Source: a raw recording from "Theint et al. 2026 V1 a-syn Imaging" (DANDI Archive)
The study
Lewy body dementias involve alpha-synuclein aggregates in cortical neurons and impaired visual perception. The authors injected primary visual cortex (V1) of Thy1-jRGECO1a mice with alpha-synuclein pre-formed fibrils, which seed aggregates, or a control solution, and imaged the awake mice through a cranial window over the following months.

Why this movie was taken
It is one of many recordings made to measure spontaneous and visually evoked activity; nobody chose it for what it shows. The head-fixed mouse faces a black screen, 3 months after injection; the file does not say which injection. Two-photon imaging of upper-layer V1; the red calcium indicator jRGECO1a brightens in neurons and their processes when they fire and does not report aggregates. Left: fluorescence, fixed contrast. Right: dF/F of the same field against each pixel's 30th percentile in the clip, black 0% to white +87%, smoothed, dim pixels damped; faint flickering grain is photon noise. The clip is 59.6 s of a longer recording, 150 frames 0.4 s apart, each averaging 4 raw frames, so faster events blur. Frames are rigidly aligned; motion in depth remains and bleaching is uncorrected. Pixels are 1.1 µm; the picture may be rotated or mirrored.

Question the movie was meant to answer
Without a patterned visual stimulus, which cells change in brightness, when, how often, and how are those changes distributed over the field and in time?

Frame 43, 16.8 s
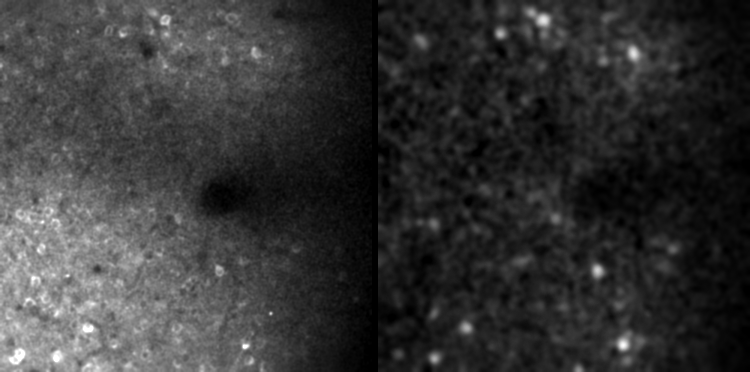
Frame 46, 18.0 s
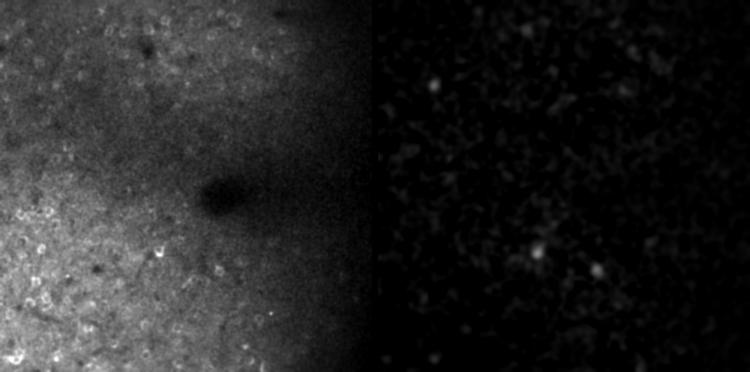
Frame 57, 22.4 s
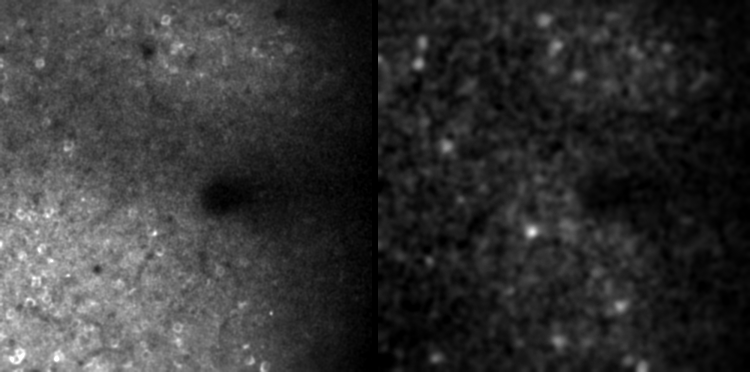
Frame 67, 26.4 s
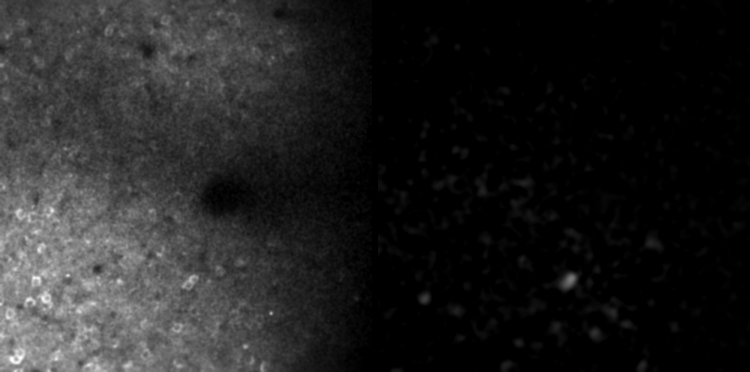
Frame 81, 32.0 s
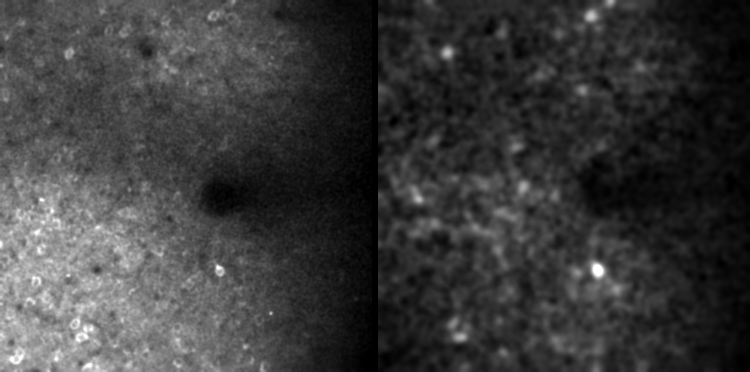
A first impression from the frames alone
The same widely separated neurons are active together at 16.8 s and again at 48.8-49.2 s. Four sites in different parts of the field match in position between two broad rises about 32 s apart. The repeating lower-field cell may be a fifth. The membership is specific: the neuron below the oval fires strongly at 23.6-25.2 and 32.0 s without the lower-left neuron being prominent. Recurrent spontaneous ensembles are known in visual cortex. This could be such a reactivation, or the brain returning to one depth during a shared rise. The notes treat the two episodes separately and describe activity as rotating.

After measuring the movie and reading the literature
Same scattered neurons active together twice, 32 seconds apart
In one minute of imaging of an awake mouse facing a black screen, four scattered visual-cortex neurons were all bright together only twice, about 32 seconds apart, but this clip cannot tell whether a cell group fired again, a shared body state returned, or the tissue came back to a similar position.

What would decide this finding could not be run or came out mixed. There is no running, pupil or depth record, and removing static-texture components weakens the match more than random signals do. I therefore confirm the observation and leave its cause open.

The four named somata are real. All four exceed three robust deviations at frames 43 and 124 and in none of the other 148 frames. They brighten in place, with lateral shifts of at most 0.3 px. As stated, the oval cell fires strongly at frames 60, 64 and 81 while the lower-left cell is quiet. The proposed fifth cell is two different neurons about 40 px apart.

Four shared cells is not remarkable: about 140 of 7,875 distant frame pairs do as much, and exact-frame vectors rank low. Between frames 41-45 and 121-125, 17 of 173 cells are active in both, where shifted traces give 6.2; but a search over all window pairs finds 17 by chance in 38% of shifted clips. Weighting by duration gives a stronger result: the block overlap of 86 exceeds the search-wide limits of 63-66 for shifted traces and 64 for burst-preserving surrogates. Some excess recurrence is thus likely, though its peak moves to neighbouring frames at other thresholds.

The cause is uncertain. Removing neuropil leaves the match (0 of 300 shifts reach it). Removing two static-texture components halves it, more than 199 of 200 random regressor sets and all 135 time-shifted copies. Removing six takes it to p 0.15, and six with neuropil to p 0.965. Frames 43 and 124 also look alike in static texture (99th percentile). Against pure depth, none of the twelve most similar other frames lights all four cells, and of 842 matched pairs only the focus itself reaches this overlap. Movement could shift the tissue and excite the cells together, so regression cannot part them.

Repeats above independent shifts occur in 5 of 5 other movies, but only 1 of 5, a grating clip, keeps them after both corrections. The same cells were not testable elsewhere. Averaging to 0.4 s could merge nearby events, and a one-minute excerpt yields only two episodes.

Recurrent spontaneous ensembles in awake mouse V1 are published (PMC8376248), and fidgets recruit stereotyped subsets (PMC9512619). The source paper could not be opened. State-linked neural co-activity is my leading account at about 45%, tissue position about 35%. Nothing conceptually new remains. The full 3,000 frames with running speed and a depth stack would decide it.

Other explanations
1. Return to a similar depth or tissue position (about 35% as main cause). For: the regression result above; static texture of 43 and 124 at the 99th percentile, 43/123 at the 93rd, 44/123 only the 74th, block average 94th; sharing of at least 4 cells climbs from 0.6% to 16% of far pairs with static similarity. Against: the four are not lit together in any of the 12 most-alike frames outside the episodes, and matched pairs rarely overlap so much. The static mask may carry leaked activity, so the proxy is imperfect in both directions.
2. Coincidence chosen afterwards (about 15%). For: four shared cells occur in 139-142 pairs; the count of 17-18 cells is not exceptional after search; exact-frame vectors rank low. Against: duration-weighted blocks beat search-wide nulls.
3. General neuropil rise without membership (about 5%). For: neuropil z 1.2-1.7 in episode one. Against: only -0.7 to 1.0 in episode two, and removal leaves the match.
4. Lateral drift, saturation, repeated frames: not supported (shift at most 0.3 px; consecutive frames always differ and the clip-wide saturated fraction is 0.03%).
Processing: averaging 4 raw frames (0.4 s) can merge events that were not simultaneous, and frames are a single plane without depth correction; the 30th-percentile baseline cannot create the repeat because the left panel shows it. A 59.6 s excerpt of a 300 s recording limits the repeat to two episodes.
The largest single-frame repeat is frames 9 and 136 (14 shared cells; null 95% limit 8), with the strongest tissue-movement signs.

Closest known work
Nearest: PMC8376248 (opened in passages), Long-term stability of cortical ensembles: awake mouse V1 layer 2/3, spontaneous activity before a blank screen, co-active groups above shuffled data, locomotion recorded. Same: recurring co-active sets without patterned stimulus. Differs: GCaMP6, many repeats, weeks; here two episodes in one minute with jRGECO1a. Nothing conceptual is left as new; only this instance.
PMC9512619 (opened in passages): fidgets co-activate up to 47% of excitatory visual-cortex neurons in stereotyped response types; behaviour filmed. It supports the state reading.
PMC7318612 (opened in passages): axial motion in awake V1 alters synaptic ROI brightness and correlations with running; it notes larger structures such as somata change relatively little. Supports keeping the depth rival.
PMC8643497 (opened in passages): striatal fibril seeding raises pairwise correlation in somatosensory cortex during whisking, not at rest; different region and injection.
PMC11060715 (opened in passages): assemblies in somatosensory cortex after stroke; method relative only.
PMC6262979 (not opened; search result): assembly-detection methods.

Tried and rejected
- Single-frame population vectors: 43/123 and 43/124 rank 857 and 766 of 7,875; 44/123 ranks 169. The measure did recover repeats at multiples of the 4 s trial in rec_16235959.
- First four-cell test used a wrong lower-left site (84,337); redone. First depth proxy contained the lower-left cell (R2 0.89); replaced with a stricter mask.
- Fixed-set P of 0.00025 not used: set chosen after looking.
- Maximum exact-frame overlap: p 0.02 against shifts, 0.175 against the burst-preserving null.
- My earlier remark that random regressors remove the match as well as static ones rested on one draw. With 200 draws it fails for two components and is only partly true for six; withdrawn.
- My earlier use of 17 shared cells as rare: withdrawn after the search-wide null.
- Fifth lower-field cell: rejected.

